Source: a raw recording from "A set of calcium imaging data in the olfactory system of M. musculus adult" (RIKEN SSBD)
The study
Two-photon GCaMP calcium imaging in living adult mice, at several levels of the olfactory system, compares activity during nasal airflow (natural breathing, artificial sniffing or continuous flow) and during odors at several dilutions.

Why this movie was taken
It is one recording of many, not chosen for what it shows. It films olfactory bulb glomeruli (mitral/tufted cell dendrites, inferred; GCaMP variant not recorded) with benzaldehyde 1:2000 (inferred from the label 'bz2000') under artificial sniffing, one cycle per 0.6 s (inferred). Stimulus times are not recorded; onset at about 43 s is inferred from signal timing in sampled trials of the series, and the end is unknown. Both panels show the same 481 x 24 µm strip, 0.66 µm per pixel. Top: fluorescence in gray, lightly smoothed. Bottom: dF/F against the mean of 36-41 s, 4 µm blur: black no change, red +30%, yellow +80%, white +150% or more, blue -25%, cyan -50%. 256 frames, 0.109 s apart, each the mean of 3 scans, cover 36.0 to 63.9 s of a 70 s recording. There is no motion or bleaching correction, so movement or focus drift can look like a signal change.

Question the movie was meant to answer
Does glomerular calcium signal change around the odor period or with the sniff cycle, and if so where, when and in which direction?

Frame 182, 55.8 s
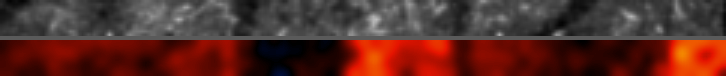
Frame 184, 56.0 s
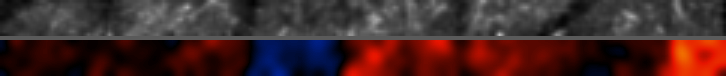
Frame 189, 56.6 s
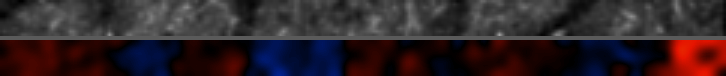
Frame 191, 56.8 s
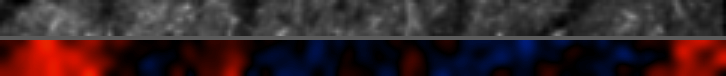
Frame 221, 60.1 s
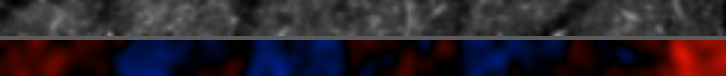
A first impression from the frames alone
After the common fall, one glomerulus collapses for about a second, then revives with sniff pulses. Frames and notes: the sniff pulse due at 55.6-55.7 s is halved. Calcium drops to about 4% above baseline at 55.9-56.0 s, reaches only about 12% at the next sniff, then climbs to 23% at 56.8 s and 33-40% at 57.4-59.1 s. Meanwhile the far and late-recruited glomeruli are at or below baseline. The notch followed by a rebound is not simple clearance or simple adaptation. Inference: a brief inhibition or receptor refractory period at odor offset may be followed by an off-response, by residual odor reaching unadapted receptors, or by airflow acting on a disinhibited glomerulus. The sniff pacing suggests renewed phasic input rather than a slow dye tail.

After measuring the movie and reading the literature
After odor ends, one glomerulus falls, then revives
In one recording, when a roughly 12-second smell ended, one smell-processing unit in a mouse's olfactory bulb fell almost to its resting level for about a second, then pulsed with each artificial sniff for about four more seconds, at a different moment of the sniff than its usual airflow pulses; the cause is untested.

No valve or PID trace, repeat, blank switch or sensory-terminal recording is available, so cause is untested. What follows is one glomerulus in one odor trial (1 of 1), with one airflow movie as control.

The first glomerulus pulses with artificial sniffs before any odor and responds to more airflow. Benzaldehyde drives it strongly for about 12 s. At the end the pulse of 55.6 s is halved, the signal touches +4% at 56.0 s, stays low until 56.6 s, climbs in sniff pulses to +33-40% at 57.3-59.1 s, and fades by 61 s. The sniff-averaged rise is 0.55, against at most 0.14 in three seconds of baseline; it survives subtraction of dark gaps. The observation is confirmed, but it is not unique: 2 of 9 regions rebound clearly, 2 weakly, 5 not convincingly.

The sniff phase separates explanations. With the third glomerulus as clock, pulses lag in 11 of 11 baseline cycles, are near zero in odor (12 of 13 within 30 degrees), and lead by 69-93 degrees in 7 of 7 rebound cycles. A fixed clock agrees, and synthetic pulses at the airflow phase are recovered there, so the analysis does not create the shift. In the airflow movie the lag persists in every cycle, and when flow falls there is no revival. This supports the reader's inference of renewed phasic activity rather than a dye tail, and speaks against simple airflow drive on a disinhibited glomerulus.

Two causes remain. Residual or re-delivered odor could act after a delivery gap or recovery from adaptation (about 45%): three of the four earliest-responding regions rebound. Or an off-response follows brief inhibition (about 35%). Evidence against each: the fourth early region hardly rebounds, and weak odor should come later in the sniff, not earlier; published off-responses are anticorrelated with on-responses, unlike here. The early phase is also ordinary in the neighbouring second glomerulus throughout, so it is new for this glomerulus, not for the strip.

Processing: each frame averages three scans, giving about 5.5 samples per sniff. This can blunt pulses and limits phase precision, but cannot make a one-second notch and four-second rebound. Baseline choice and undeducted offset rescale dF/F. The excerpt ends at 63.9 s, so recovery from the undershoot is unseen. Lateral shift is excluded to one pixel; axial shift is not.

Nearest opened work, PMC13066794, reports post-odor OFF activity in mitral/tufted glomeruli; sniff-phase advance by odor is also known. What may be new is notch plus rebound at a changed phase. The likely source, Iwata et al. 2017, could not be read. A sound, modest, single-trial case of a known kind.

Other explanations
(a) Off-response of bulb or sensory neurons (brief inhibition, then rebound or recovery), about 35%. For: notch, slow build-up, few ROIs, later deep undershoot, phase unlike G1's odor phase. Against: G1 was strongly excited during odor, while published OFF activity is anticorrelated with ON; single trial. 
(b) Ordinary airflow drive on a disinhibited glomerulus, about 5%. Against: phase nearly opposite to G1's airflow pulses in 7 of 7 cycles and no rebound after flow decrease. Left open: odor history could itself move the airflow phase. 
(c) Early-phase cells in G1 outlasting the late ones, which could belong to either (a) or the favoured view: neighbour G2a leads G3 by a similar 37-78 deg in the rebound and already leads in 9 of 11 baseline and 12 of 13 odor cycles by more than 30 deg, so this early phase is a normal one in the strip. Given no separate probability. 
(d) Focus or movement, about 7%. Against: checks and the selective phase change. Axial shift untested. 
(e) Slow dye decay, about 2%; excluded by the rise from near baseline. 
(f) Chance or trial-specific fluctuation, about 6%: baseline maximum is 0.14 against 0.55, but baseline is only about 7 s and G7 shows rises of 0.42 during odor.

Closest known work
Nearest, PMC13066794 (opened at matched passages): two-photon imaging of mitral/tufted dendrites in mouse glomeruli, 5-s odors, PID-checked; persistent OFF responses anticorrelated with ON, release of inhibition suggested. Same: post-odor glomerular activity in mitral/tufted dendrites. Differs: awake, population level, no sniff phase in the passages read; here a strongly ON glomerulus falls and is re-excited. 
PMC3578271 (opened at matched passages): OFF responses in 3% of responding juxtaglomerular cells and 2% of responding glomerular regions. Same: offset-evoked rise. Differs: separate ON and OFF units. 
PMC8059884 (opened at matched passages): glutamate input to mitral/tufted cells sometimes returns slowly after offset. Differs: no notch and rebound in passages read. 
PMC7378796 (opened at matched passages): sniff-locked GCaMP; odor-evoked phase advance in putative mitral cells. Same: phase advance. Differs: nothing post-odor in passages read. 
PMC4585128 (opened, search words gave no match; abstract): habituation after 30-s odor reflects reduced input. 
PMC7335155 (abstract only): antagonism at sensory neurons. 
Patterson et al. 2013 PNAS, 'odor afterimage': seen only as a citation, not opened. 
Left as possibly new: the sequence notch, then sniff-locked rebound with a phase unlike the same glomerulus's airflow and odor phases, in one trial.

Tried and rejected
Single-glomerulus claim: rejected, the edge patch about 90 um away also rebounds. Lateral drift, duplicates, saturation, shared background: not found. Phase shift as a detrending effect: rejected by synthetic controls. Unmasked airflow drive and flow decrease alone: disfavoured. 
Measurements against my reading: G2a starts early but hardly rebounds; the early phase is already normal in G2a, so it is new for G1, not for the strip; rebound earlier, not later, than odor pulses; edge and G2b lead in 7 of 7 rebound cycles but their baseline phase is scattered and modulation tiny, so only G1's change from airflow phase counts; G7 rises as much during odor as after it.

